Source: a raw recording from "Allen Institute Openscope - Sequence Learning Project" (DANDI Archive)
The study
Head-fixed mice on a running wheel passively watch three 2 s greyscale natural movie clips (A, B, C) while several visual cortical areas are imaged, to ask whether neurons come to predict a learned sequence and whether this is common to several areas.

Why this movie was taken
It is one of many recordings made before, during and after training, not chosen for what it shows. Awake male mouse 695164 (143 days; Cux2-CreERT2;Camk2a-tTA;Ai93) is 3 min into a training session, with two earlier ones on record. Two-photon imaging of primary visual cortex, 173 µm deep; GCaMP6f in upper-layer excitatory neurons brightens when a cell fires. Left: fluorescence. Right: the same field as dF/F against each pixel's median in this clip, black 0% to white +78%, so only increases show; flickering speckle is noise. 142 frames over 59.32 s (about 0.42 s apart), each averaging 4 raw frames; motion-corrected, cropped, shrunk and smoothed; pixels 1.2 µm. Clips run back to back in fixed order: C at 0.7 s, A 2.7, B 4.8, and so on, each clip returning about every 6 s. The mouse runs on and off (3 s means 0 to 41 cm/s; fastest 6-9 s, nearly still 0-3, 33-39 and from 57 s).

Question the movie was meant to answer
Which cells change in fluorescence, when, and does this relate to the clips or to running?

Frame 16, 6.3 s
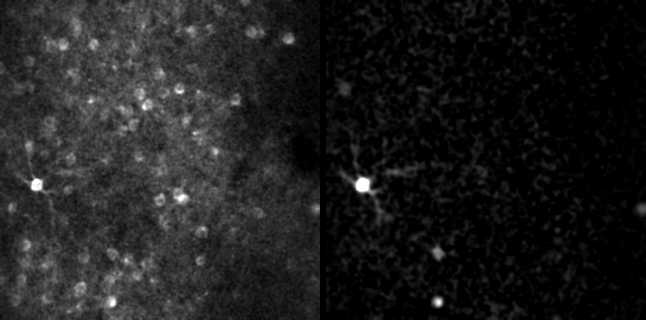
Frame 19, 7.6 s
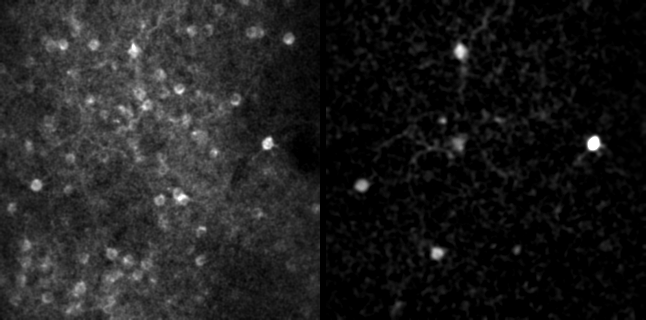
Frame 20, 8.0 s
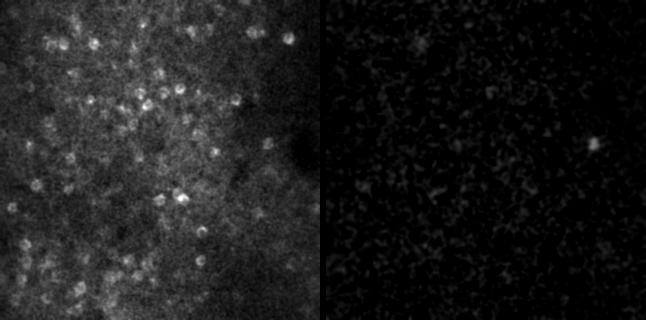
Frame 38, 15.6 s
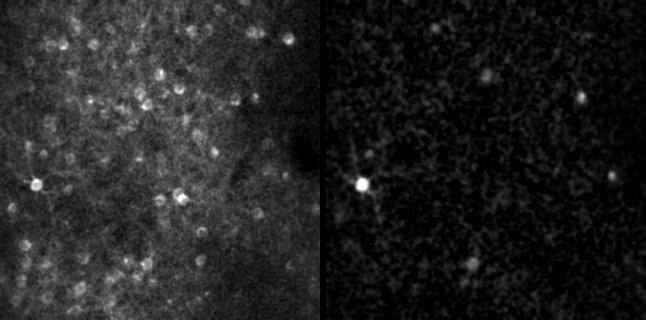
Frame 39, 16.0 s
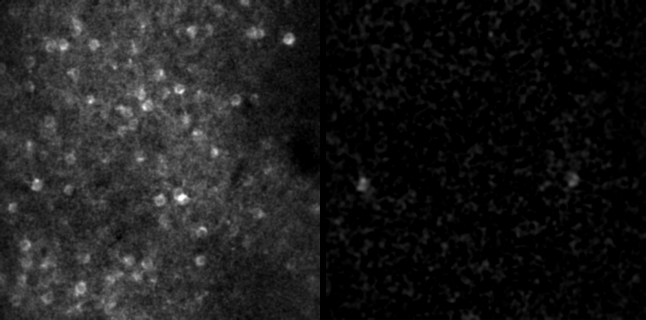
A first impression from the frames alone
A four-step firing sequence across the B-to-C change returns together on three passes about 18 s apart. Seen (frames and notes): burst neuron, then late-B neuron, then arbour, then vessel-side soma at 6.3/6.7/7.2/7.6 s, at 24.0/24.4/25.2/25.7 s, and at 42.1/42.5/43.3/43.8 s. The three arbour sprays fall only on these passes, and the other members appear on other passes separately or in part. Inference: each cell is timed by the clip, but a shared slow variable may decide whether the whole chain is expressed. The passes are three clip cycles apart, so a slow arousal or gain rhythm (or mere chance in ten cycles) could select them. Two of the three passes are the first B-C change after a still period, but the middle one is not. The pattern was picked after looking, so it is a hypothesis.

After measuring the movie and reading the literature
Movie-timed V1 cells coincide on some passes
Four visual cortex cells of one mouse were all active on 3 of 10 showings of a film-clip join, but three of them are simply timed by their own moment of film, and after allowing for how the four were chosen their coincidence is no more than chance plus busier and quieter showings would give.

Tests that could not be run come first: the whole-session trial covariance, the spectrum of a slow gain and the pupil are not in these one-minute movies. The selection test, which could be run, went against a special foursome.

What is seen. Four well-separated units, a burst-firing neuron, a neuron active at the end of clip B, an out-of-focus arbour and a soma beside the vessel, are all active across the B-to-C change on 3 of 10 passes. The arbour also returns weakly at 49.2 s. The order is loose: arbour and vessel soma peak in the same frame on the first of these passes, and the late-B neuron's main peak comes last on the third.

The same cells were found again on two other days. In the random-order session the late-B neuron fires on 9 of 9 B clips and no other clip in its window. The arbour fires on 7 of 7 C clips and the vessel soma on 6 of 7, neither on any B, A or grey, and both on all three C clips that did not follow B. The sequence of these three is therefore the order of their film moments, not one cell handing on to the next. The burst neuron joined only 2 of 9 B clips and fires at other times too.

Why together? Among 41 active cells, two foursomes reach three joint passes; independent shuffles give at least one 44% of the time (p=0.15), and shuffles that keep each pass's overall activity do so 89% of the time. Shared activity itself is real in both training movies of this mouse, even without the busiest pass (p=0.01 and 0.0005). The four covary on day 139 (p=0.002), but late-B hardly contributes. Running correlates with activity in both movies, at p=0.05 under a shift test whose floor is 0.05, and does not account for all covariation. One of two other mice showed shared activity. Arousal is an inference.

Could processing have made this? Four raw frames are averaged to 0.42 s, so one-frame differences in order are at the limit. The excerpt supplies only ten passes, which favours coincidences. dF/F against the clip median shows only increases, but traces were taken from the left panel, whose brightest pixels are clipped. Movement does not explain sharply lit dendrites, brightness changes of at most 2%, and clip-specific timing; day 139 brightness rose up to 5.5% around running, so weak events there are less safe.

Movie-timed episodes with variable gain are published, nearest PMC8397750. The equal 18 s spacing has a 17% chance. This is an ordinary case of a known kind.

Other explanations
1. Independent responses and selection after looking, about 25%. For: such a quadruple arises in 44% of independent shuffles and the observed number is not significant (p=0.15); late-B does not covary on day 139. Against: population variance and the covariation of the other three exceed independence.
2. Intrinsic linked chain, about 2%. Against: arbour and vessel soma respond to C without B on 3 of 3 chances, late-B fires without C on 5 of 5; order slips on 2 of 3 passes.
3. Slow rhythm near 18 s, about 2%. For: equal spacing. Against: 17% by chance and no clear lag-3 peak. One minute cannot exclude it; the whole session would be needed.
4. Processing or movement artefact, about 2%. See full report.

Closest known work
Nearest: PMC8397750 (opened at passages): mouse V1 L2/3 responses to repeated natural movies are sparse episodes, precise in time and variable in gain; correlated components across neurons have trial factors; locomotion and arousal are raised as gain sources. Same principle. Differs: 30 s movies and emphasis on weeks. Left as new: only this instance, that the order of cells across a B-to-C join persists as separate clip responses when clips are reordered, in one mouse.
PMC4534383 (opened at passages): variability in visual cortex largely shared, multiplicative gain plus additive offset. Same explanation; gratings in the passages read.
PMC8967903 (opened at passages): Allen calcium data; running goes with more V1 activity on net and higher reliability. Same state effect; no sequences of cells.
PMC10849505 (opened at passages): V1 L2/3 imaging during multi-day sequence learning; temporal structure changes. Similar experiment; asks about omissions and substitutions.
PMC12021030 (abstract only): quasi-periodic arousal-linked spiking cascades in stationary mice affect sensory encoding. Closest to the rhythm idea; not opened.

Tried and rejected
Arbour only on three passes: rejected. Same order on all three: rejected. Special foursome: not supported, p=0.15 even against independence. B-to-C change as trigger: rejected for late-B, arbour and vessel soma. Running as whole explanation: not sufficient; in the main movie only the burst neuron relates clearly to speed (rho 0.79) and on day 139 none does. 18 s rhythm: no support. Shared gain in every mouse: no, absent in the stationary LM mouse (variance 1.1 vs null 4.5), so the test can come out negative; present in a nearly stationary PM mouse (45.1 vs 11.5). My first quadruple counts were corrected in a check. Not runnable: whole-session covariance, spectrum of gain, pupil.

